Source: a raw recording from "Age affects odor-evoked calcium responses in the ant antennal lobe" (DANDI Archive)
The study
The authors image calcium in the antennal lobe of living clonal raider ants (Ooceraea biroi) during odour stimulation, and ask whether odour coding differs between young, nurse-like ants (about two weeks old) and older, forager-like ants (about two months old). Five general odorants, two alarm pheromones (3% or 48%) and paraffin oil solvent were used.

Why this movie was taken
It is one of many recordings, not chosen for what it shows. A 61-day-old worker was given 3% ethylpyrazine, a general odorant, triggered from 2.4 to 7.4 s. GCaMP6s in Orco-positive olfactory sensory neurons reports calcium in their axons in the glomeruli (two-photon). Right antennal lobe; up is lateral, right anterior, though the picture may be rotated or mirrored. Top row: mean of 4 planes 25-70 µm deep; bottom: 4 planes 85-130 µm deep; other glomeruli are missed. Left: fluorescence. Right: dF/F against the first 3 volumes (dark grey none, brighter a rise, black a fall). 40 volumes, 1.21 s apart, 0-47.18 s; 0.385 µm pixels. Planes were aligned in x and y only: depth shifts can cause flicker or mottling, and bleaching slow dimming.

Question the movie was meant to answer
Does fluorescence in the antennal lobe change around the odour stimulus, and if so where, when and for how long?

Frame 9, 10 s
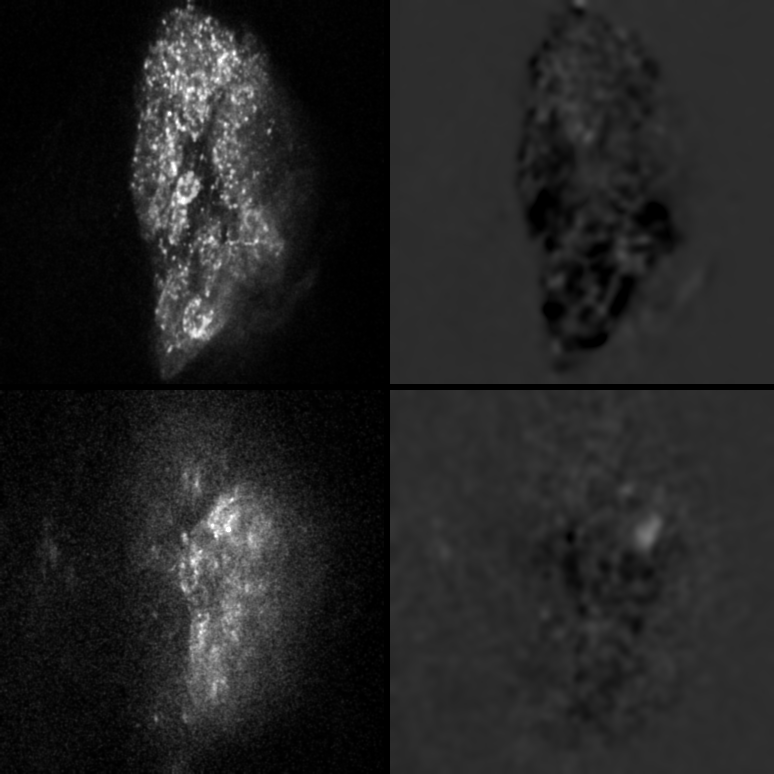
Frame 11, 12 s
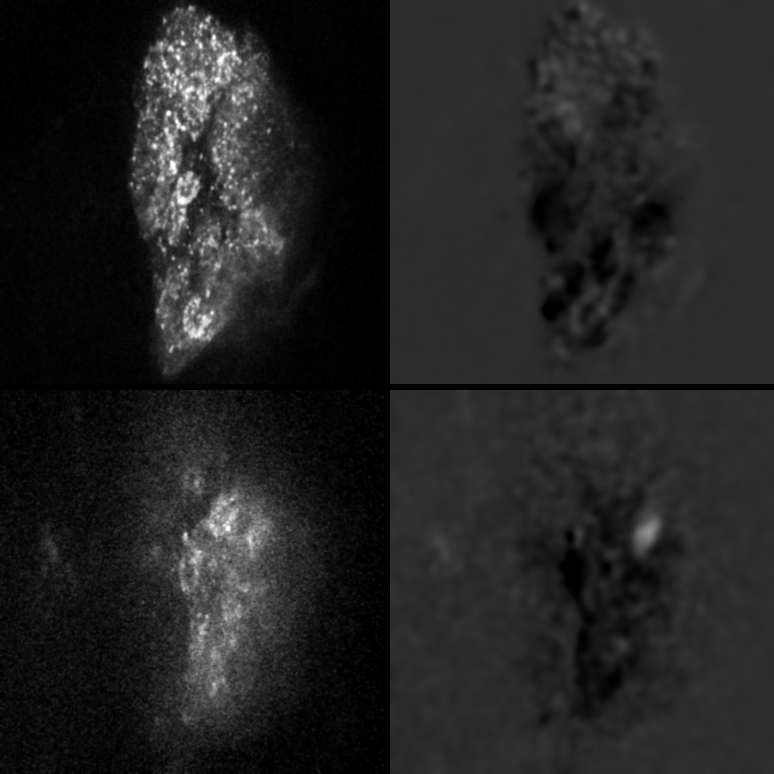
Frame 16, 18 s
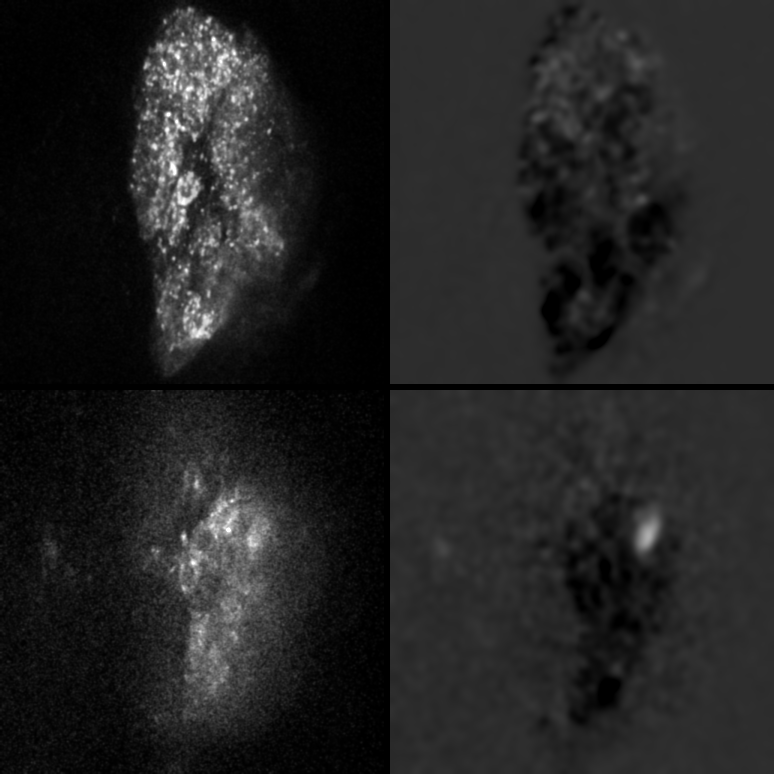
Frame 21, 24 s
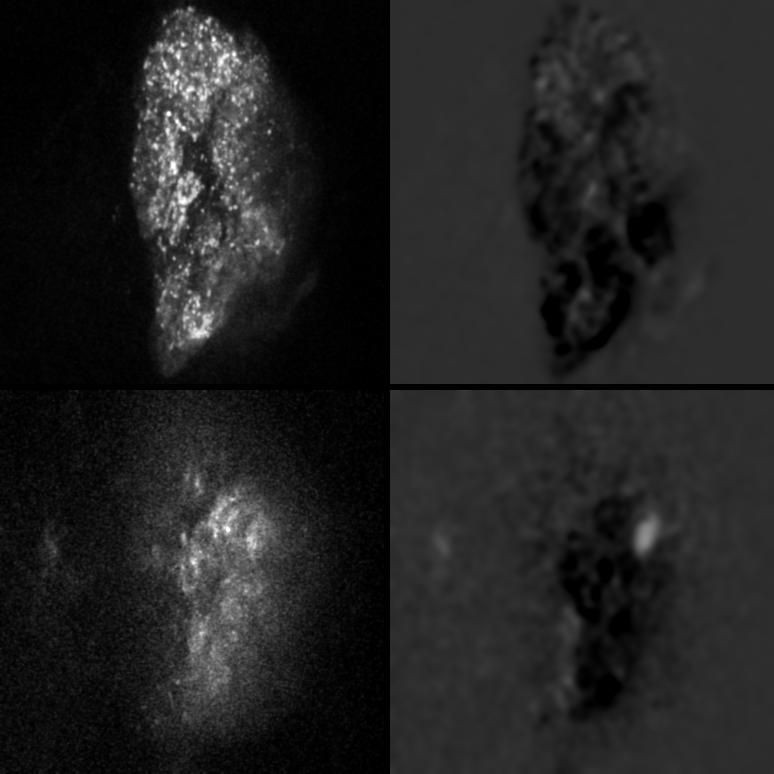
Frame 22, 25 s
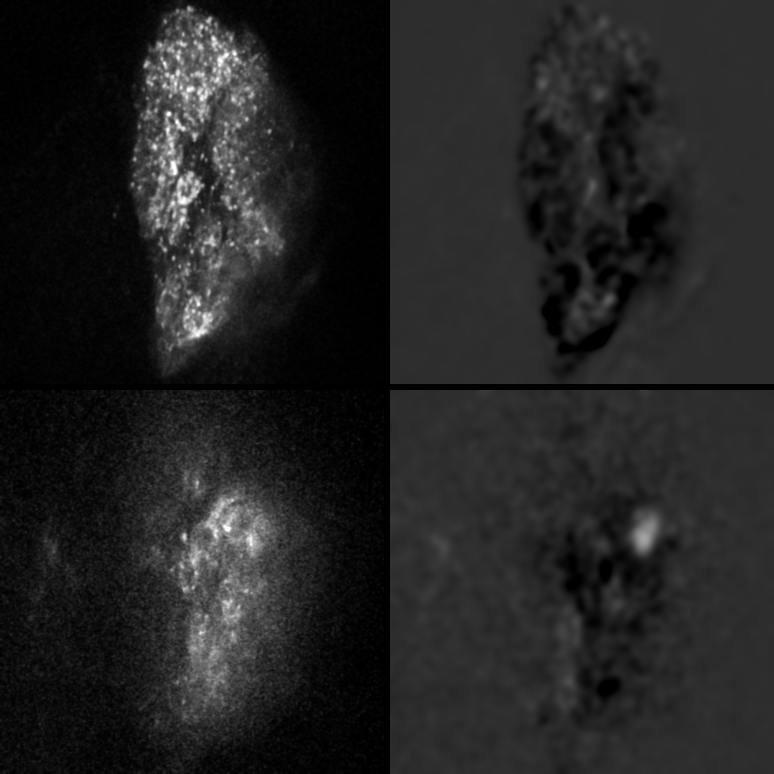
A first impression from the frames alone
Sensory axons of one glomerulus hold raised calcium for nearly 40 s after a 5 s odour trigger. Seen: a compact patch is at baseline at 7 s, rises at 8-10 s, reaches about 60-65% by 16-18 s and is still about 50% up at 47 s, with at most a slow decline. It keeps its place and shape while its neighbours darken, brighten and recover. The notes record the same glomerulus rising late and lasting in a second ethylpyrazine trial, but not with 4-methyl-3-heptanol. Known: GCaMP6s clears within seconds, so calcium must still be entering. Inference: either ethylpyrazine lingers at the antenna, or this receptor is slow to shut off. If it is the receptor, the glomerulus would carry a memory of a past odour rather than its current presence.

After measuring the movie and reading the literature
One ant glomerulus stays lit after an odour
In 3 of 4 recordings with the odour ethylpyrazine (2 of 3 ants), calcium in scent-neuron endings rose in one small, similarly placed spot of the ant's smell centre and far outlasted the 5-second trigger, staying up to the end of the recording, nearly 40 seconds, in the two that could be followed cleanly; whether the scent or the nerve signal lingered was not tested.

The test that would decide the cause, vapour at the antenna, was not available, and the only solvent movie was unusable as a control. What follows concerns a long response, not its mechanism.

Ants read odours through sensory axons that converge, by receptor type, on glomeruli. Here a 61-day-old clonal raider ant received a 5 s ethylpyrazine trigger, and one compact patch in the deep antennal lobe rose and did not return to rest. Patch fluorescence was at baseline at 7.3 s, +15% at 8.5 s, about +60% at 17-19 s and +46% at 47.2 s. Relative to its surroundings, it kept 78% of its plateau. No other part of the deep lobe rose above 4%. A lobe-wide brightening from 26.6 s is separate, starting 18 s later.

Counting this movie, the rise appears in 3 of 4 ethylpyrazine movies and 2 of 3 ants. Onset was 8.5-9.7 s in all three. It lasted to the end in the main movie and in the other ant, where raw signal fell from +80% to +19-30%. In the main ant's second trial it is clean only to about 29 s. The third ant shows none, perhaps because its glomerulus lay outside the planes. The main ant's single heptanol trial shows none.

Some measurements count against a clean reading. The lobe dimmed about 10% as the patch rose, and the planes were not corrected for depth. In the other ant, different spots flickered to +26%. Averaging four planes could merge glomeruli or, with a depth shift, change brightness. The shared onset and place, stable neighbour texture and absence with heptanol make this unlikely.

The authors expect responses at frames 9-14, so the onset is ordinary. If removal lags as arrival does, persistence after the odour is nearer 34 s than 40 s (inference). GCaMP6s is too fast to explain it (established knowledge). Lingering odorant (55%) and slow receptor or neuronal shut-off (35%) both remain; 'memory' is not shown.

In the text that I read, the source paper does not report this; it describes slow decline only for 3-hexanone in PGb of old ants. The nearest paper opened shows minutes-long, receptor-dependent firing in flies and cites pyrazine ligands as similar; that cited original could not be opened. Prolonged axonal calcium is also known in flies. What is left as new is an ant example, repeated in two ants. A photoionisation trace, solvent and single-plane data from the same ants, longer trials and a second pulse would decide the cause.

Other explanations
1. Receptor or neuron slow to shut off (about 35% if the response is real). For: prolonged receptor-dependent responses are known in flies, and pyrazine ligands are cited as similar. Against or silent: untested here; with only one responsive glomerulus found, selective persistence cannot be judged. Nominal decay constants of 84, 38 and 51 s exceed or approach the record length and the 38 s value is contaminated, so they favour neither cause.
2. Depth shift bringing a bright glomerulus into view (about 6%). For: depth not corrected; in the main movie the deep lobe dims about 10% as the patch rises; in the other ant depth-like flicker gives other patches up to +26%. Against: same onset and similar place in 3 movies; neighbour texture correlation 0.92-0.99; lobe dimming only 0-4% during the rise in the second trial; not seen in heptanol, which shows similar dimming (about -10%).
3. Calcium retained in the axon by presynaptic modulation or slow clearance (within the 10% other). No test.
4. Late lobe-wide brightening (below 2% for the long rise). In the main movie it begins 18 s after onset; it does inflate the patch at 27-34 s, and the second trial after about 30 s.
5. Airflow or solvent (about 3%). Against: absent in 1 heptanol trial given through the same olfactometer. The oil movie cannot test it.

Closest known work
Nearest opened: PMC4735300 (Boyle et al. 2016; passages read). Fly Or42b neurons fire tonically for minutes after 0.5 s of certain odorants and mask later odours; the effect follows Or42b into another neuron. It says this resembles pyrazine ligands for Or33a and Or59b, citing Montague et al. 2011 ('some supersustained'). Same: odour-specific sensory response outlasting the pulse, and a link to pyrazines. Differs: fly spikes, not ant axonal calcium; receptor cause was tested there and not here. Left as new: only the ant, the glomerulus and its repeat in 2 of 3 ants.
PMC3116233 (Montague et al. 2011): not in the open collection, not read; probably the closest precedent.
PMC5960692 (Ludke et al. 2018; passages read): 'prolonged' is one of three classes of fly ORN axonal calcium response, with photoionisation-checked pulses; most positive responses fell to baseline within 20 s.
PMC6581506 (abstract only): fly ORN axonal calcium is sustained on long timescales.
PMC11265976 (source; opened): slower decline with 3-hexanone in another glomerulus of old ants.
PMC2841603 (listing only): odour maps in another ant.
The 2023 clonal raider ant imaging paper was not reached (a check tried a guessed id), so it may show this.

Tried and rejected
Display or saturation artefact: raw intensity agrees. xy drift and spliced frames: none in the main movie. Lobe-wide dimming or brightening: ring-normalised traces keep the plateau. Chance patch: rest-of-lobe maximum +4% in the main movie, but +14% and +26% in the two repeats against patch means of +33% and +53%, so the margin is smaller there. Misplaced region in heptanol: the region from the same ant's second ethylpyrazine trial was registered into it (panel correlation 0.96) and read -4 to -23% after frame 5; a free search found at most +4%. The same search recovered the patch in all three positive movies. Third ant: a transferred region stayed between -15% and +7%; the free-search maximum (+16%) was a fluctuating speck far from the patch position, and its glomerulus could lie outside the planes. Same glomerulus: between the main ant's two trials the registered position agrees to about 9 px (3 um); across ants only by eye. Projection and excerpting: the panels average 4 planes 15 um apart, taken from 8 of 33. Averaging can merge or dilute glomeruli and hide others, so 'one glomerulus' and 'the only responder' are not proven; averaging alone cannot create a rise in time, but with a depth shift it could. The movie uses all 40 volumes, so no frames were picked. Decay constants as evidence for cause: rejected. A second ethylpyrazine-responsive glomerulus for comparison: none clear.

